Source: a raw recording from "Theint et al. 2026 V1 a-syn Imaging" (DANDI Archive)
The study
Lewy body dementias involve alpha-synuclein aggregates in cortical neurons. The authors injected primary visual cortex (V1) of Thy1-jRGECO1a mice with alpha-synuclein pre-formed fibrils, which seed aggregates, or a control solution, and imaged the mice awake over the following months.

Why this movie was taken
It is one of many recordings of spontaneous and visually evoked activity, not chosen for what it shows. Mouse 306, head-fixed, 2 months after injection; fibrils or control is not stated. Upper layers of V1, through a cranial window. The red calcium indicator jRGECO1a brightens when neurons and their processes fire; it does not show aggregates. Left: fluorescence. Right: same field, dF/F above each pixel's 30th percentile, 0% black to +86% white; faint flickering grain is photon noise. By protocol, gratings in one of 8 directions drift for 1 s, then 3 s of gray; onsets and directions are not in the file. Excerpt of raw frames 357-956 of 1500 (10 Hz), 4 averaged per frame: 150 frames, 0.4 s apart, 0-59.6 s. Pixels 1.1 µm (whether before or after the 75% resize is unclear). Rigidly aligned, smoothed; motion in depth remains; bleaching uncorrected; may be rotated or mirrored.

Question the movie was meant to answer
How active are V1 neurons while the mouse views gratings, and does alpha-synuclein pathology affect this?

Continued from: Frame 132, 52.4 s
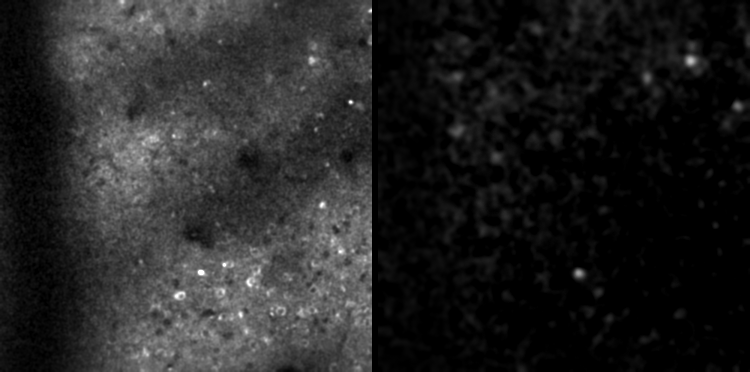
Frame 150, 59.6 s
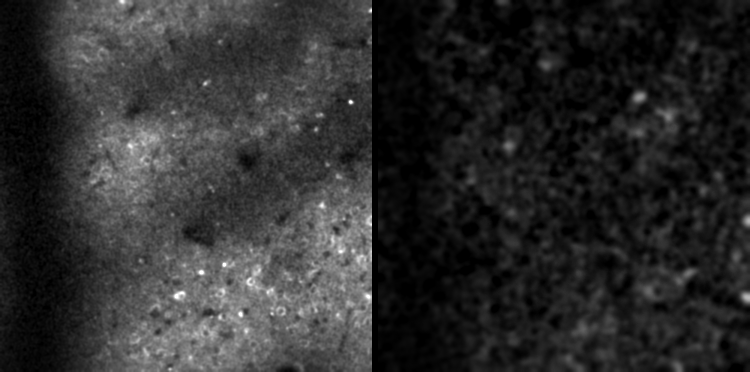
V1 ends the excerpt with sparse, rotating activity that still carries the grating cycle. The neuropil is raised at 53.6 s and low through 54.8-56.0 s. At 56.4-56.8 s more than twenty neurons join a broad recruitment: the round lower soma and an upper-right soma saturate or nearly so, with left-patch cells. Many of them, including the round soma and a left-patch cell, also fired at 24.4-24.8 s, 32 s earlier, as expected if the same direction returned. The network is almost silent by 57.2 s, quiet again at 58.8 s, and broadly raised now, when few somata stand out.

Individual neurons give good evidence of firing. A lower ring becomes a brilliant filled disc at 56.0-56.4 s and is a ring again by 57.2 s, consistent with a burst and clearance. Another lower soma brightens at 53.6 and 57.2 s, in opposite neuropil states, suggesting repeated spiking. A right-margin cell is raised at 58.4 s, falls to baseline at 58.8 s and fires again now. The round lower soma declines from its 56.8 s peak but remains raised to 58.4 s, suggesting continued spikes.

Without the mouse's treatment, none of this shows an alpha-synuclein effect.

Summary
In upper-layer V1, spiking admits calcium, which jRGECO1a reports in pyramidal somata; the neuropil pools signal from many dendrites and axons. Over 59.6 s, activity was sparse and rotated among small groups: on average about 8 of roughly 210 sources that ever lit were clearly raised in a frame, from none to about 25. Clear bursts include 8.4-8.8 s, the left-patch cells at 16.4 s, the top-edge pair at 28.8 s, the lower and right-margin cells at 47.2 s, and 56.4-56.8 s.

The rotation follows the stimulus. About a quarter of the variation in field-wide signal lies at exactly one cycle per 4 s. Neuropil in the lower tissue peaks about half a second before that in the upper-left tissue. The cells active at one phase of the cycle (0.4-0.8 s after each multiple of 4 s) form patterns that return after 32 s (mean correlation 0.55), weakly after 16 s (0.22), and at no other spacing tested.

The field-wide lulls are probably real quiet spells. Small fixed spots, rings and a capillary-like line persist through them, the spots' contrast does not follow the background, and tissue structure at 29.6, 30.8 and 49.6 s matches the average frame. The steep falls suit the indicator: somatic peaks dropped to a median 40% in 0.4 s, and half-decay in Thy1-jRGECO1a mice is 110-180 ms (PMC6181368).

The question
The movie answers the activity half well and the alpha-synuclein half not at all. These neurons respond to the gratings. Eight directions at 4 s each make a 32 s round, so a pattern that repeats every 32 s means different neurons prefer different directions. The weaker 16 s repeat suggests some prefer an orientation whichever way it drifts, if directions advance in equal steps. Examples are the same lead cells at 8.4-8.8 and 40.8 s, and at 16.4 and 48.4 s. Other recordings of this mouse and of another mouse show the same 32 s repeat.

Not all activity is evoked by a particular direction. The lower-tissue rises late in each cycle do not repeat after 32 s, and single cells fire off the cycle, as at 30.0 s. I cannot give spike rates, because dF/F is relative to each pixel's own baseline. Stimulus onsets and directions remain inferred. An effect of pathology requires treatment identity, control mice and repeated sessions; aggregates are not visible here.

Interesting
1. Single neurons fire without a visible neuropil rise (30.0 and 50.0-50.4 s). Their input may be too sparse or local to resolve, or intrinsic excitability may be high. Confident of the dissociation, unsure of the cause. Test: faster imaging with targeted patch recording.

2. Lower-tissue neuropil and cells peak late in each cycle, just before the direction-specific group in the upper and left tissue. This could be an untuned response to a stimulus change, anticipation of a regular sequence, arousal, or a difference in retinotopic position. Confident of the timing, unsure of the cause. Test: align to stimulus onset, jitter the interval, and track pupil and running.

3. Several small bright spots, such as one at the edge of the right-hand dark band, persist throughout; the steadiest vary by only 5-12% in contrast and show no clear response. They could be lysosomal indicator deposits, which jRGECO1a is known to form (PMC4846379, PMC6181368), autofluorescence, or silent or unhealthy cells. Confident they persist, unsure what they are. Test: spectral imaging, then histology for lysosomes, lipofuscin and phosphorylated alpha-synuclein.

